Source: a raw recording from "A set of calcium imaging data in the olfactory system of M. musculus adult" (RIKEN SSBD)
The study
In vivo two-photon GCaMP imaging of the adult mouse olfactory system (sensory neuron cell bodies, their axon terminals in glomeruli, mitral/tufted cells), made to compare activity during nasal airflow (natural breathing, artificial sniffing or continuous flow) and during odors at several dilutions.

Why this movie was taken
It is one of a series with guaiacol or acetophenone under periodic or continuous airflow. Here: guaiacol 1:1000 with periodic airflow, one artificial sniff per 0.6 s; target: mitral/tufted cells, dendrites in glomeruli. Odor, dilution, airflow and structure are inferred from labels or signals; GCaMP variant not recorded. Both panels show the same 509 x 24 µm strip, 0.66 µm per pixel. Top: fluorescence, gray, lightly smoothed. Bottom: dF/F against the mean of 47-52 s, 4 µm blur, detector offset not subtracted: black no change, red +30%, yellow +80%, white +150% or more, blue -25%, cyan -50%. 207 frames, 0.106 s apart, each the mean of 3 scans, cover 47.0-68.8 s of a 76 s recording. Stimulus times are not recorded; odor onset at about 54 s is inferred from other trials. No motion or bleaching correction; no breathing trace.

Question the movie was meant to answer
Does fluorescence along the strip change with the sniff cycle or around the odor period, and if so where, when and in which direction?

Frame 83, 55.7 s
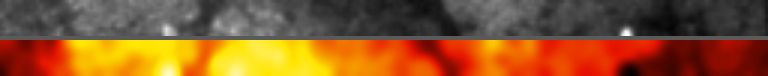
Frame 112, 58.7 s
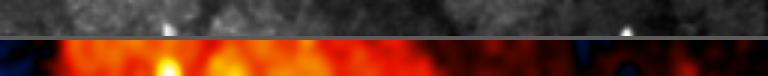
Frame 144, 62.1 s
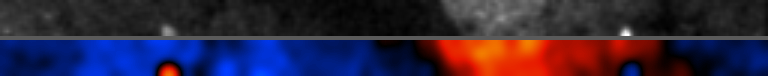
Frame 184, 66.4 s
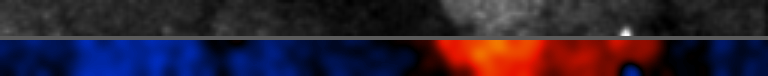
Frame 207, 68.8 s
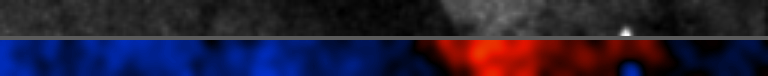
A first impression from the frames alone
Airflow-driven dendritic calcium is enlarged for more than 7 s after guaiacol, in one domain only. Seen: sniff peaks were about +20% before odor and reach about +60% afterwards, more in the core, at the same 0.6 s interval. The peak-to-trough swing grows about 1.7-fold while left-half dendrites sit below their mean. The earlier notes report the same enlargement in a second guaiacol trial and after acetophenone, but no such peaks under continuous airflow. Known: sensory neurons can respond to airflow, and glomerular circuits have strong lateral and presynaptic inhibition. Inference: this glomerulus gains sensitivity to airflow after odor, through reduced lateral or presynaptic inhibition, facilitated release or raised excitability. Residual odor delivered by each sniff is a serious alternative, but it would have to drive this domain alone, although the left half was the more odor-sensitive.

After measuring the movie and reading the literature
Airflow-locked glomerular signal nearly doubles after an odor
In four of four recordings with pulsed air, one patch of a mouse's smell center gave calcium pulses about 1.7 to 2.1 times larger after an odor than before it, for at least 6 seconds, while neighboring patches weakened or stayed about the same; leftover odor has not been ruled out as the cause.

Mitral and tufted dendrites in this strip follow each artificial sniff with a small calcium pulse even before odor. Guaiacol lights up much of the strip for about 6 s. Afterwards the domain just right of the middle falls well below its resting level, then resumes with pulses almost twice the earlier size.

Two tests the explanation needs cannot be run here: a blank-valve trial and a vapor measurement. What is seen is a larger sniff-locked signal. Its cause is not seen.

The signal itself is secure in 4 of 4 periodic-airflow trials. The core swing grows 1.89-, 1.77-, 2.08- and 2.08-fold. In the main movie 12 of 12 cycles from 61.0 s exceed every pre-odor cycle. A scan of the strip finds one contiguous run of 15 or 16 of 48 bins enlarged, about 150 um, perhaps more than one glomerulus. Left windows fall and the far right stays near baseline. Two continuous-airflow movies have no such peaks, but without air pulses they cannot test gain. Motion is sub-pixel in the periodic trials and no core pixel is clipped. Averaging three scans per frame could not double one domain only.

The first reader set residual odor aside because the left half looked more odor-sensitive. That does not hold. The left half has the larger peak, but the core and flank lead at odor onset in 6 of 6 movies, which usually goes with high sensitivity. Traces of vapor could drive this domain alone.

Timing within the sniff divides the evidence. In 2 of 2 guaiacol trials the enlarged peaks keep airflow timing to within about 1 ms, although odor-driven peaks come about 80 ms earlier. A gain change predicts this. In 2 of 2 acetophenone trials they advance by 30-33 ms toward odor timing, and the swing equals that during odor. Residual odor fits that, as could a stronger, faster response. The guaiacol swing also declines by 10% and 18% over 6 s, as slow wash-out would. The acetophenone swing is flat and its timing moves further toward odor timing, which simple wash-out does not predict.

Release from the visible left neighbors is poorly supported: acetophenone doubles the core while the left is near 0.9. Off-strip inhibition, sensory-neuron changes and neuromodulation are untested.

I put a local gain change at 45% and residual odor at 40%. The nearest opened paper, PMC13066794, already shows glomerulus-specific activity lasting seconds after odor. What remains is the growth of a pulse-locked response in an odor-excited domain. The likely source paper could not be opened, and the six movies look like one field, presumably one animal.

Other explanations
Residual odor carried in by each sniff, about 40%. For: core and flank lead all other windows at odor onset in 6 of 6 movies (e.g. Gua112 frame 72: core 0.37 and flank 0.40 of their own maximum, left 0.05, far right 0.13; in Acp106 at frame 73 far right ties at 0.26). Early latency often marks high sensitivity (established knowledge), so traces could drive this domain alone. The first reader's argument that the left half is more odor-sensitive rests only on its larger peak. Also for: acetophenone timing shift, equal acetophenone swing during and after odor, guaiacol decline. Against: unchanged timing after guaiacol (weak odor may act late, so not decisive), build-up, flat acetophenone swing, core mean only 1.03-1.13 under continuous flow (adaptation could hide a tonic drive).
Sniff-gated persistent post-odor activity without changed airflow sensitivity, about 8%: no comparable tonic elevation under continuous flow.
Stronger air pulse after odor, about 5%: far right 0.85-1.01 and left lower; would need pressure sensitivity in this domain only.
Imaging or display artefact, about 2%: small shifts, no clipping, opposite changes in neighbors in the same frames, 4 of 4 repeats.
Off-strip disinhibition and neuromodulation are possible causes of a gain change and untested.

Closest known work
Nearest: PMC13066794 (opened in passages). Two-photon imaging of mouse mitral/tufted dendrites in glomeruli, 5 s odors including acetophenone. Same: glomerulus-specific activity that outlasts odor by seconds. Differs: awake mice and free odor exposure, with ON and OFF ensembles nearly exclusive; here an ON-responding domain is enhanced, and what grows is locked to imposed air pulses. Left as new: the local, roughly twofold growth of that sniff-locked signal.
PMC6397952 (opened in passages): some mitral/tufted cells encode concentration decrements sniff by sniff; spikes, single-sniff time scale, no lasting airflow gain in passages read.
PMC7378796 (opened in passages): sniff-locking without odor in sensory and projection neurons; post-odor growth not in passages read.
PMC13116878 (opened in passages): glomerulus-specific basal activity partly driven by airflow; different time scale.
PMC4585128 (abstract only): odor responses habituate after 30 s odor; opposite direction, different test.
Patterson, Lagier and Carleton 2013, PNAS (odor afterimage): seen only as a reference in PMC13066794; not found in PMC.

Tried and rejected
Global change of sniff strength: far right is near baseline and left is lower. Motion: sub-pixel shifts in periodic trials; Gua110 (continuous) drifts about 2 px. Clipping: none in the core after odor. Averaging and excerpting: each frame is the mean of 3 scans, which lowers peaks equally before and after and cannot create a local doubling; the strip is a narrow cut at one depth, so glomerular identity and off-strip events are unseen; the excerpt ends at 68.8 s, so duration and recovery are unknown. dF/F scaling cannot explain it because swings were taken from the gray panel. Release from visible left neighbors: time courses do not match for acetophenone. A check windows used 0.632 s; fits at 0.5995 s gave 1.73-2.06. A check post-odor output was cut off; checks repeat what was lost.

